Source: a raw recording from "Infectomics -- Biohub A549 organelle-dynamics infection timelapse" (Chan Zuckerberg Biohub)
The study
Live human lung adenocarcinoma A549 cells carrying a fluorescent organelle reporter are imaged in 3D over time, by label-free and light-sheet microscopy, uninfected or infected with Zika or Dengue virus. With this marker, uninfected and Dengue (MOI 5) fields are listed.

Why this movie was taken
It is one of 12 uninfected control fields (this one in well A4; no virus or vehicle added), for comparison with infected wells. Top: fluorescence, green = TOMM20 (mitochondria), magenta = mCherry viral infection sensor; from general knowledge, such sensors are anchored in the endoplasmic reticulum and enter the nucleus once cut by viral protease. Bottom: label-free phase, same field, one plane. 0.168 µm per pixel; 32 frames, 24.9 min apart, from 5 h to 17.88 h after the other wells were infected (the start time is an interpretation of the archive's label). Frames 4-6, 8, 24 and 26-28 are empty and shown black. Fluorescence is a projection that may not span the whole cell depth, with gamma 0.7; the brightest parts can saturate. Bleaching, drift and focus are uncorrected. Fields of one well may overlap. The field was not chosen for any event.

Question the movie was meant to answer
Without virus, how do the mitochondria, the sensor signal and the cells' shape and position behave over these hours?

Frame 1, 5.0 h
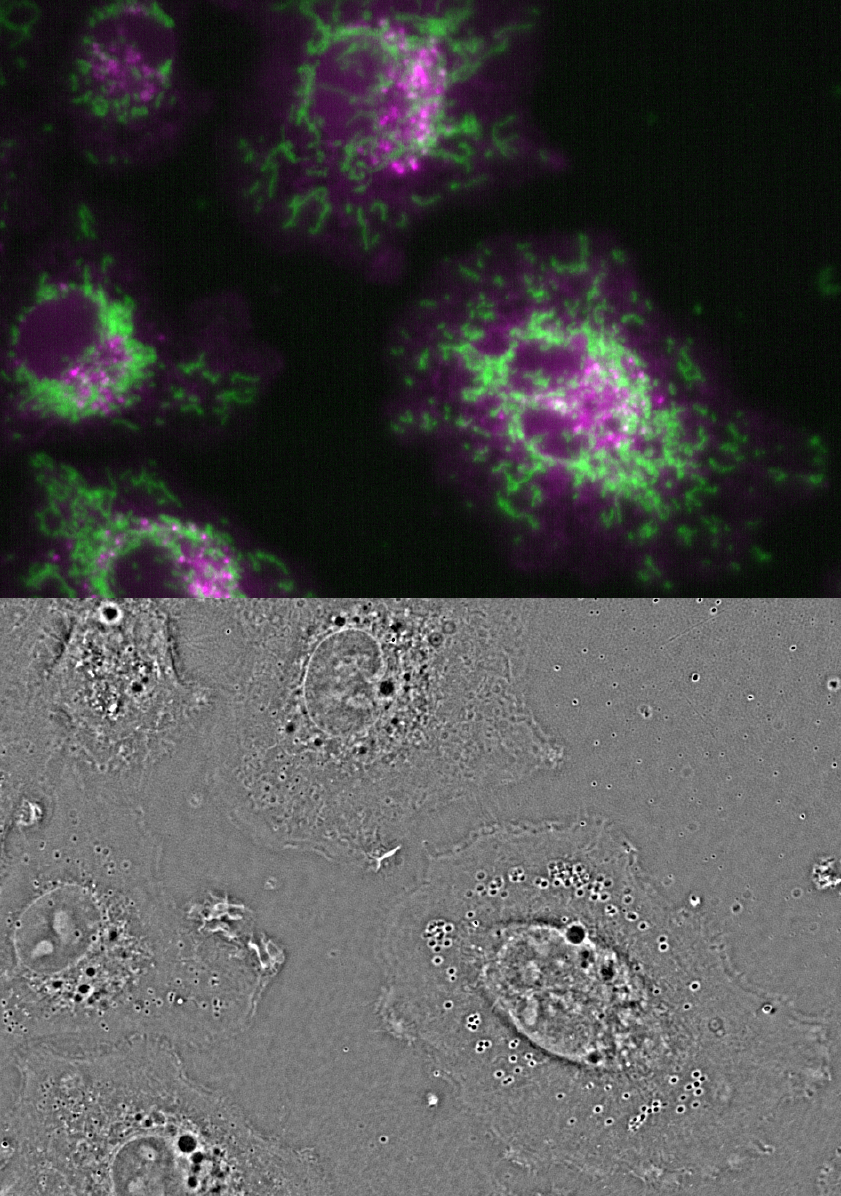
These A549 cells, derived from human lung adenocarcinoma, are spread sparsely on the substrate, with about two fifths of the field still free. TOMM20 is a receptor of the import complex in the mitochondrial outer membrane, so its signal outlines the whole mitochondrial population, which cells continually remodel by fusion, fission and transport along microtubules. The mCherry sensor is probably ER-anchored until viral protease frees it to enter the nucleus, as in a published dengue reporter of this type [PMC9640912]. Without virus, this field tests how much mitochondria, sensor and cell shape vary on their own.

At 5 h the cells look alive and adherent, with thin, broad lamellae and distinct nucleoli. Mitochondria crowd around the nuclei and thin out toward the edges as separate short rods and curved tubules; the upper cell has longer tubules than the large right-hand cell, so neighbours already differ without infection. The large cell probably has two nuclei: two pockets poor in mitochondria and sensor puncta sit side by side over separate groups of nucleoli, though a deeply lobed nucleus could look similar. The sensor is brightest in clumps and small puncta beside the nuclei, not in an obvious ER network; they could be lysosomes, where mCherry keeps fluorescing [PMC3931630], or Golgi-region membranes. A smooth sensor haze also covers the nuclei of the upper and left-hand cells, about four to six times the thin cytoplasm, so some nuclear signal is present from the start without virus. The large cell also carries clusters of round refractile bodies in its outer cytoplasm, perhaps lipid droplets or other vesicles, which phase alone cannot identify.

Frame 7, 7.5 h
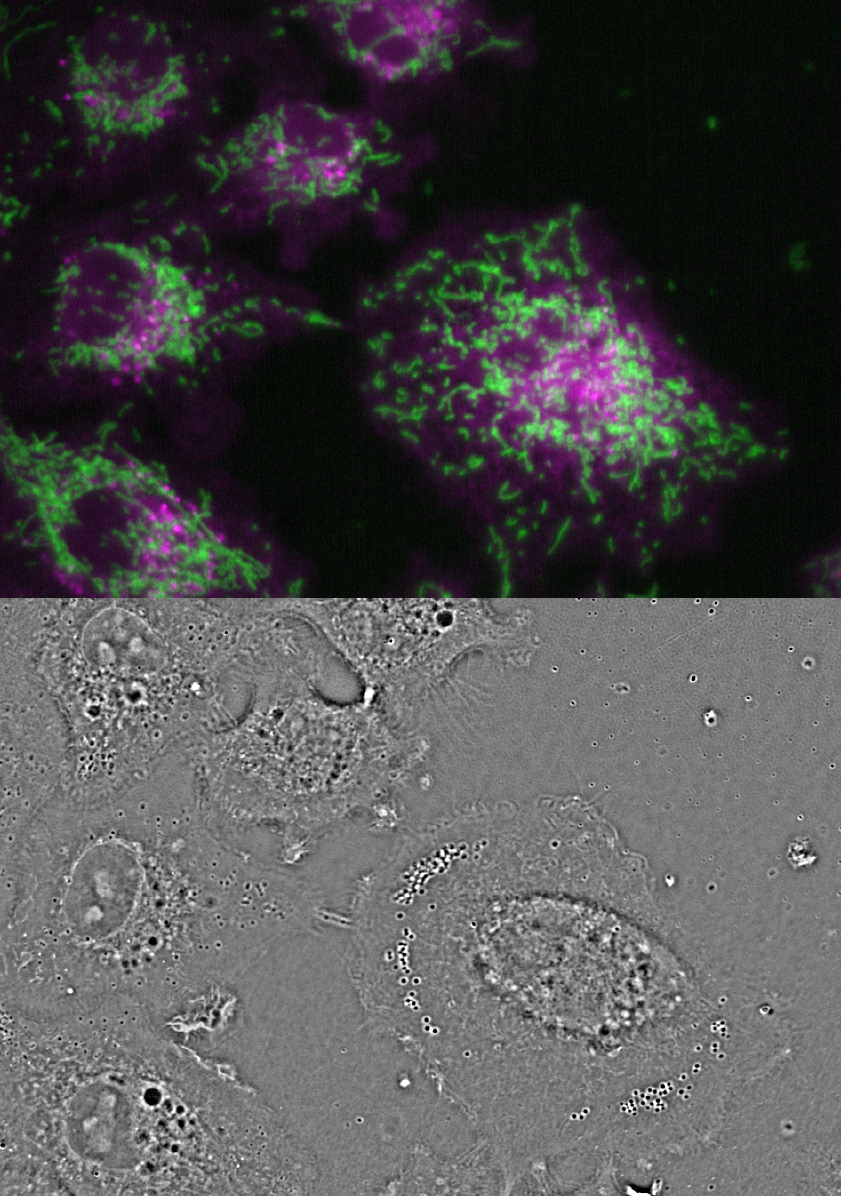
The upper cell has very probably divided during the unrecorded gap. At 5.8 h it was one broad cell with a single nucleus and visible nucleoli; by 7.5 h two smaller cells occupy its place, facing each other across an arched gap with a bright knot where they touch, perhaps the midbody region, and fringed by fine fibres like those left when a rounded cell retracts and respreads. In another uninfected field of this well, a cell rounded up at 7.5 h and 25 minutes later was two flattening daughters with the same arched cleft and knot, so the gap here is long enough. No rounding or cleavage was recorded in this field, so a neighbour moving in is not strictly excluded. Both cells contain mitochondria and sensor puncta, as expected if the organelles were shared out.

The left-hand cell withdrew its mitochondria-bearing lobe by 5.8 h, then sent a tapering process toward the large cell, with mitochondria reaching its tip, probably along microtubules. In the large cell, the refractile bodies gathered progressively from scattered clusters into peripheral arcs, suggesting directed transport or cytoskeletal confinement, while its trailing extension shortened. The smooth sensor haze over the left-hand nucleus has not risen, and the nearer of the two new cells carries one like its presumed parent, so this nuclear signal needs no virus.

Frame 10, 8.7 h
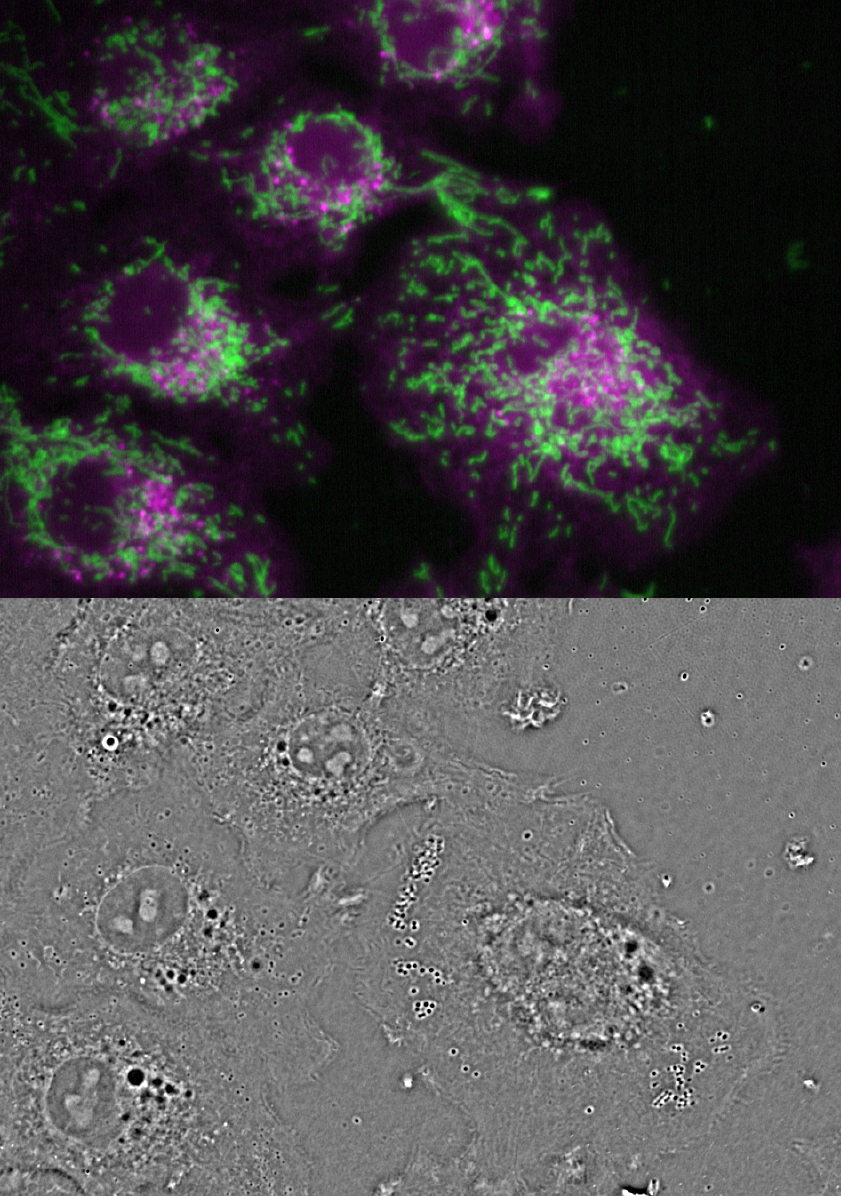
The two upper cells have flattened and regained interphase form: nuclei with distinct nucleoli, unresolved at 7.5 h, are now clear in both, and the arched gap between them has largely filled. This strengthens the case for a recent division, though flattening of a migrating cell could also expose its nucleus. By 8.3 h the nearer one had sent a long process along the large cell's upper margin; mitochondria there are elongated and aligned, probably carried along parallel microtubules. By 8.7 h the contact is broader, so ownership of some mitochondria is unclear.

The left-hand cell lost its thin process by 8.3 h and pushed out a mitochondria-rich lobe on another side, which was largely emptied of mitochondria 25 minutes later, suggesting repeated exploratory protrusion. In the large cell, the refractile arcs have loosened, so any confinement is reversible.

The nearer upper cell and the left-hand cell keep a smooth sensor haze over their nuclei, roughly four and three times the thin cytoplasm. The cell below the left-hand cell behaves differently: its nucleus is darker than the cytoplasm around it. Greater thickness over the nucleus alone should affect all of them alike, so baseline leakage of free mCherry, varying from cell to cell, is more likely.

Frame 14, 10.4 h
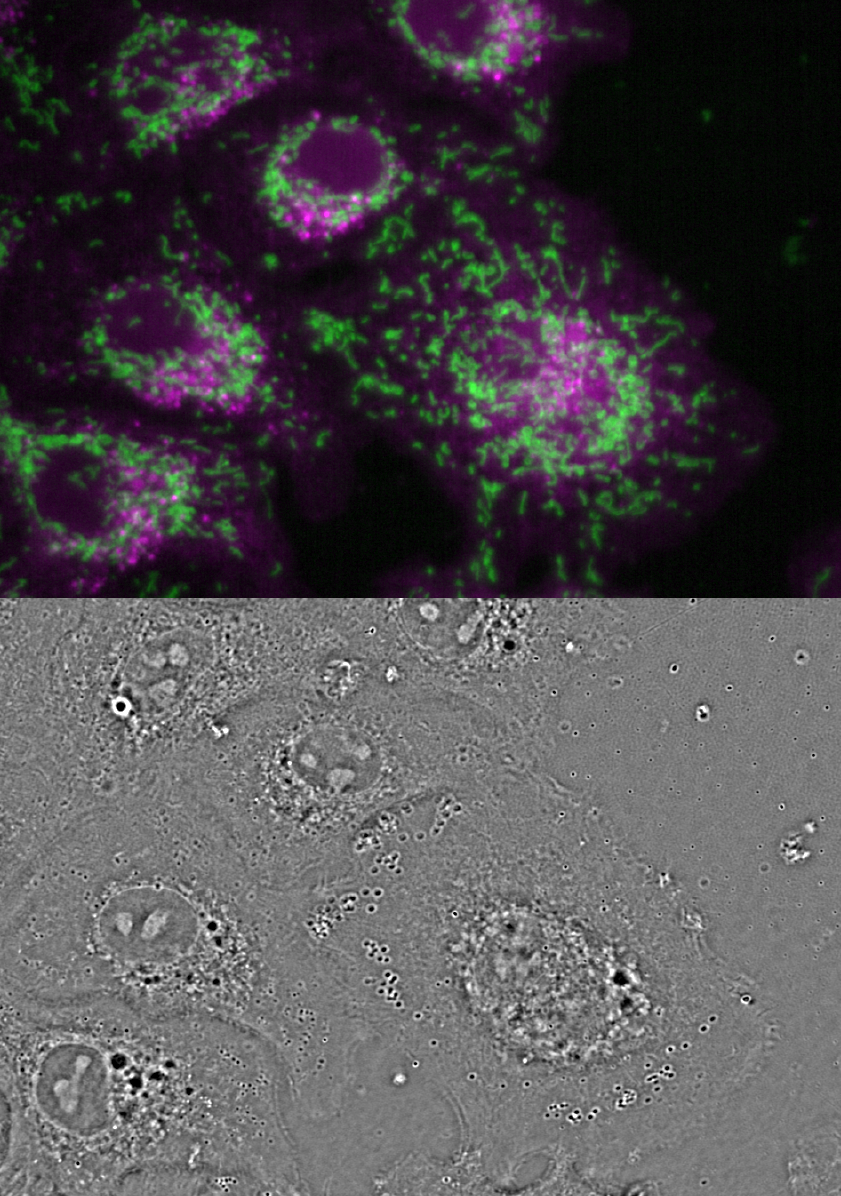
The large cell is spreading into the gap beside the left-hand cell and carrying organelles into the new territory. Its margin advanced as a broad lobe, and from 9.6 h a tight mitochondrial cluster sat near the tip with refractile bodies at the same spot, so the lobe probably belongs to this cell, with both carried by transport or cytoplasmic flow. The left-hand cell also extended a thin sheet with sensor haze but few mitochondria, suggesting that actin-driven protrusion can run ahead of organelles.

The aligned mitochondrial bundle between the upper cell and the large cell persisted to 9.6 h, then gave way to scattered, variously oriented tubules by 10.4 h. The process probably retracted or lost its parallel microtubules.

As the upper cell's mitochondria drew into a tighter perinuclear ring, its nuclear sensor haze stood out more clearly, yet its brightness did not rise and if anything fell by about a tenth from 8.7 h. It is therefore a steady baseline pool, perhaps free mCherry or leaky cleavage, rather than new release from the ER; HeLa cells expressing mCherry without infection also show it in their nuclei [PMC13399571]. Faint nuclear signal by itself would be weak evidence of infection, but at the same hour the bright nuclei in a dengue-infected field of this plate are about two to six times brighter.

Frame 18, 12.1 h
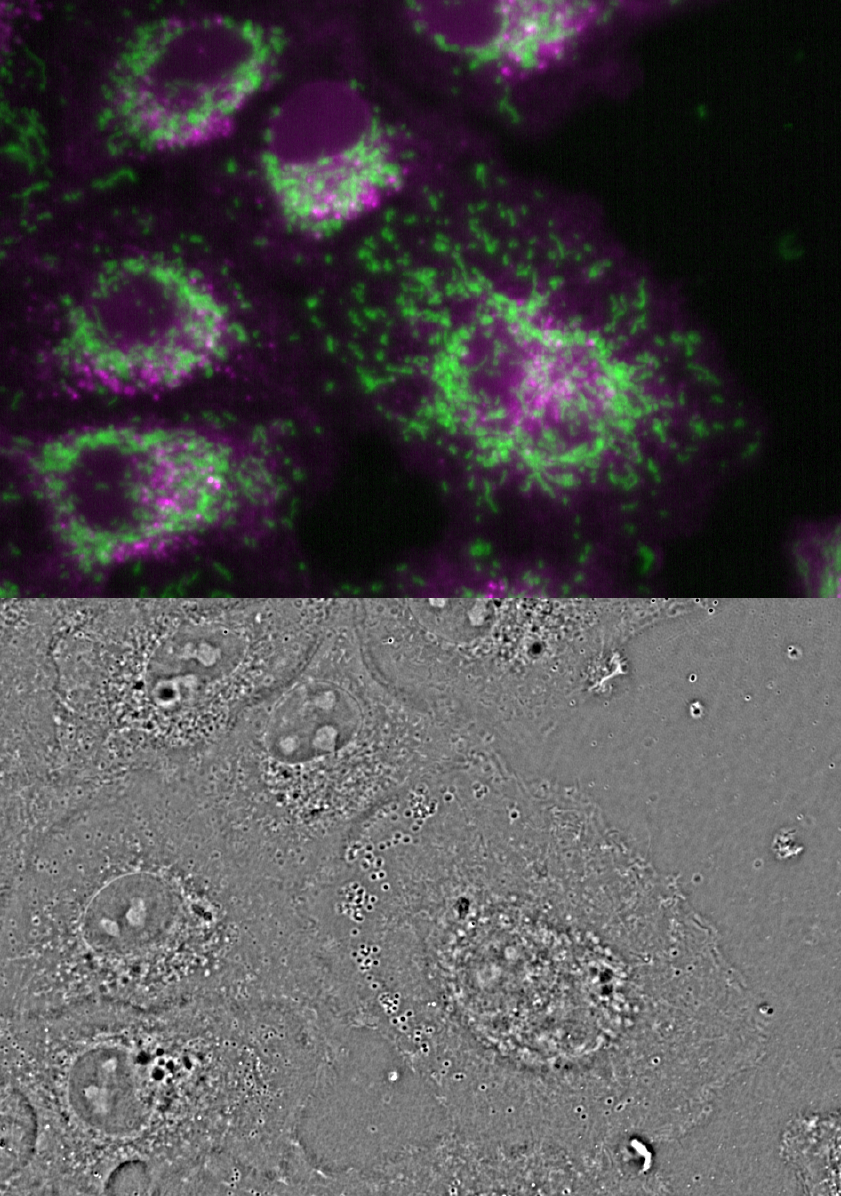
The upper cell is polarizing: its nucleus and organelles have moved to opposite sides of the cell. At 10.4 h mitochondria ringed the nucleus; the nucleus began shifting away from the large cell by 11.2 h and had moved about 5 µm by 12.1 h, while mitochondria and sensor clumps remained packed on the side facing that neighbour. The cell also tapers between its two upper neighbours, which may squeeze it, although dynein or actomyosin forces could also move the nucleus. Its smooth sensor signal follows the nucleus even where few mitochondria surround it, without brightening, supporting a steady nuclear pool without virus.

In the large cell, the mitochondrial cluster in the inner lobe dispersed by 11.2 h, and mitochondria in the extension below the nuclei then thinned to a fraction of their earlier number. The share close to the nuclei did not clearly rise, so these organelles were redistributed within the cell rather than drawn in to the centre. Refractile bodies instead remain as an arc along the inner margin, while the lower groups have largely disappeared, moved or left the focal plane. The two organelle types now separate, so shared cytoplasmic flow alone is less likely; different motors or anchors probably hold them.

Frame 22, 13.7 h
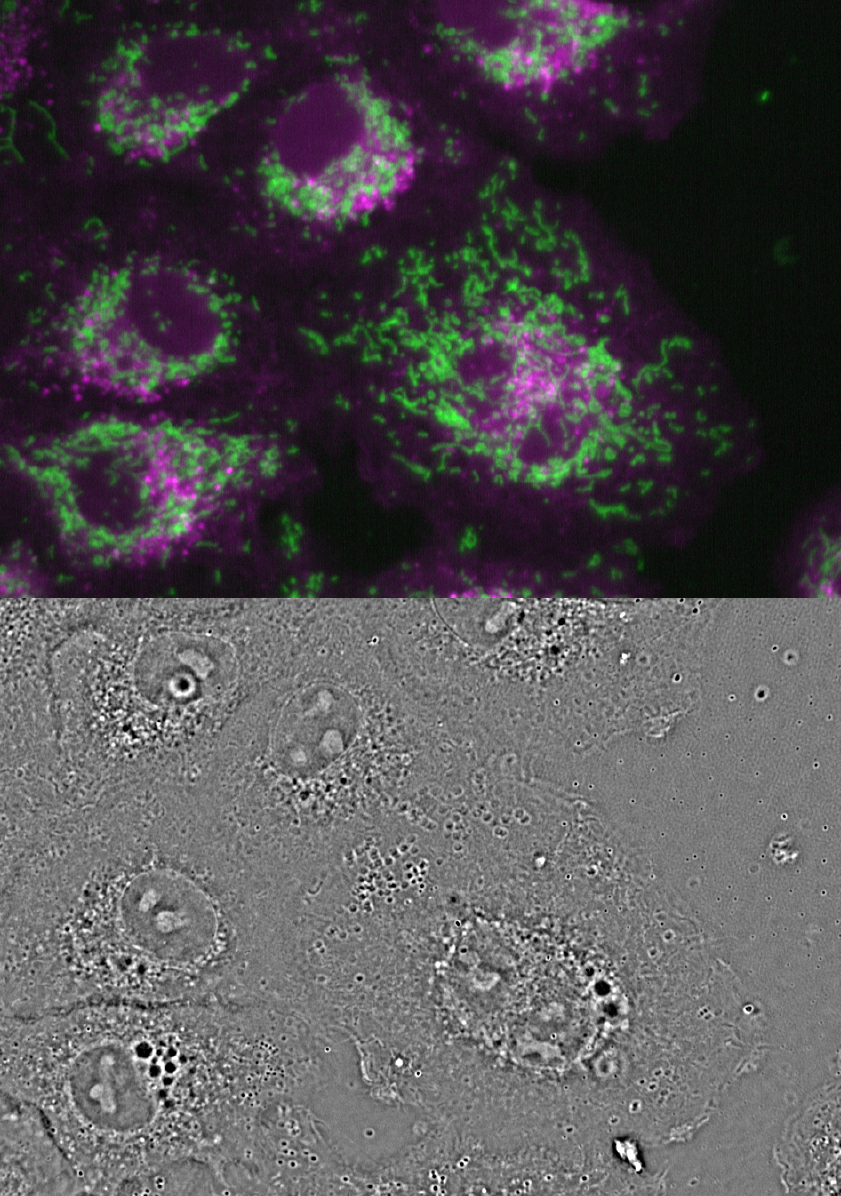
The left-hand cell is reversing its polarity while the upper cell keeps its own, so nuclear and organelle position is set cell by cell and needs no virus. In the left-hand cell, mitochondria first massed on the side facing the large cell and lay across the nucleus at 12.5–12.9 h. By 13.7 h the nucleus had moved about 8 µm toward that neighbour, with mitochondria and sensor clumps mainly behind and below it, probably through microtubule motors or actomyosin. Its smooth nuclear sensor haze kept nearly the same level throughout, but showed more clearly once mitochondria no longer crossed it. The upper cell's compact mitochondrial cap opened into a crescent, still on the side facing the large cell.

The large cell's refractile arc drew together toward the upper cell by 13.3 h, then loosened into a cluster, while its mitochondria lay as longer, bent tubules. Its ruffled lower edge helped shrink the enclosed gap below by about a third, half of that loss coming after 13.3 h, again with few mitochondria: actin-driven spreading leads. Two puncta-poor areas with nucleoli flank its central organelles, as at 5.0 h, which supports two nuclei, although a lobed nucleus remains possible.

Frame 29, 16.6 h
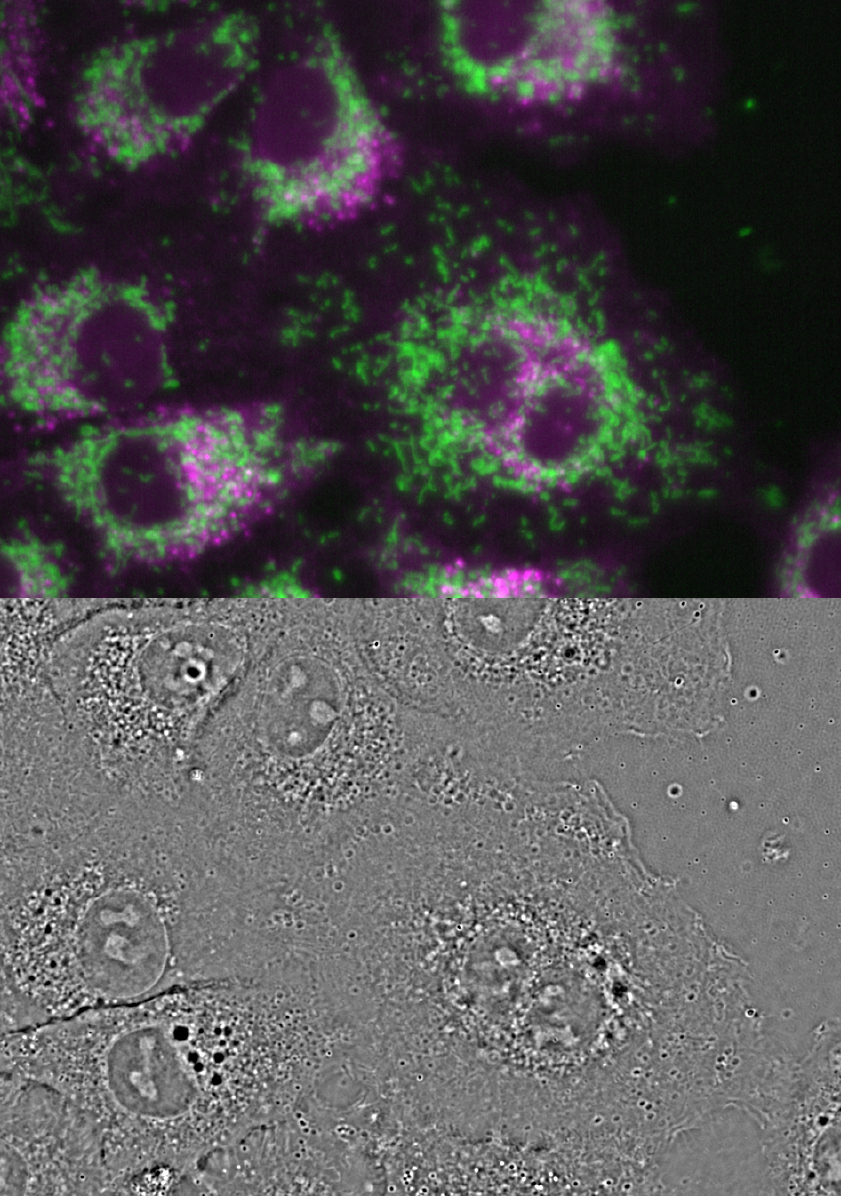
The large cell most likely has two nuclei: each now shows its own rounded outline and nucleoli, with mitochondria and sensor clumps packed around and between them. Failed cytokinesis or cell fusion could explain this, though a deep connecting lobe is still possible. Its mitochondria formed roughly radial tubules by 15.0 h, some aligned toward the ruffled free edge, probably along microtubules. By 16.6 h shorter rods predominate, which may reflect fission, but softer focus across the field weakens that reading.

The refractile cluster dispersed by 14.1 h and regrouped along the margin toward the upper cell and free edge, again separate from most mitochondria. Below, spreading cells have nearly closed the gap, with few organelles in the new sheet.

The left-hand cell retreated from the large cell after 15.0 h, yet kept its mitochondria on the far side of its nucleus, so this polarity lasted for hours. The sensor shows no new nuclear rise; its baseline haze persists without virus.

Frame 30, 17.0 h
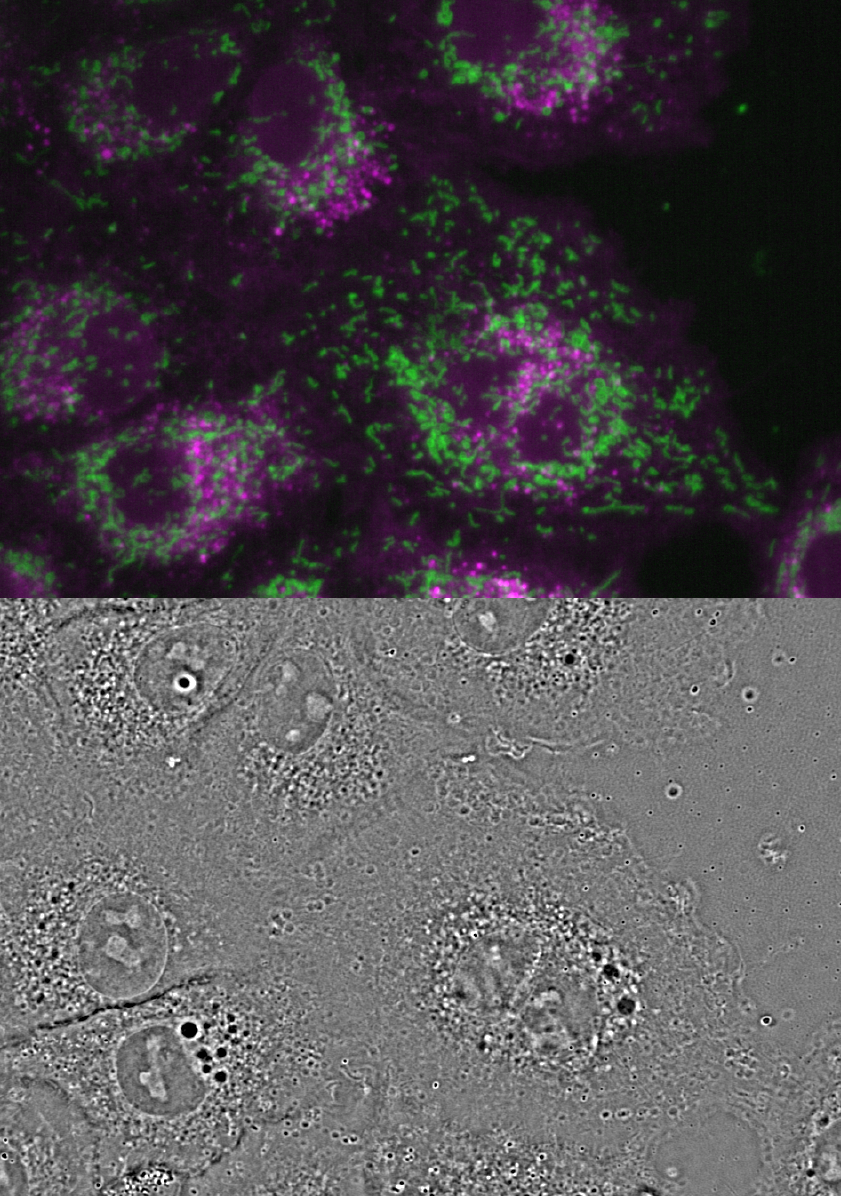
The large cell is redirecting some mitochondria into particular parts of its thin periphery rather than emptying its centre. A new string of long tubules runs from below the nuclei into the lobe facing the right-hand neighbour, where mitochondria are about half as many again as at 16.6 h, probably carried along parallel microtubules; a smaller gain lies toward the upper free edge. The share of mitochondria far from the nuclei is almost unchanged, about two fifths, so the looser look of the perinuclear mass mostly reflects sharper focus, perhaps at a lower plane, which may also exaggerate the local gains. The free edge advanced little, so these organelles are entering a sheet that had already spread.

Straight, bent and short mitochondria coexist here, which weakens my earlier suggestion of a general shift toward fission at 16.6 h. Some peripheral mitochondria now reach the zone of refractile bodies along the upper margin, so the two populations are less separate than before.

The sensor clumps resolve into discrete round puncta, as they did at 5.4 h, favouring lysosomes or endosomes over Golgi membranes, although no marker confirms this. In the left-hand cell, mitochondria now appear across the nucleus, probably lying beneath it. The smooth nuclear haze shows no rise.

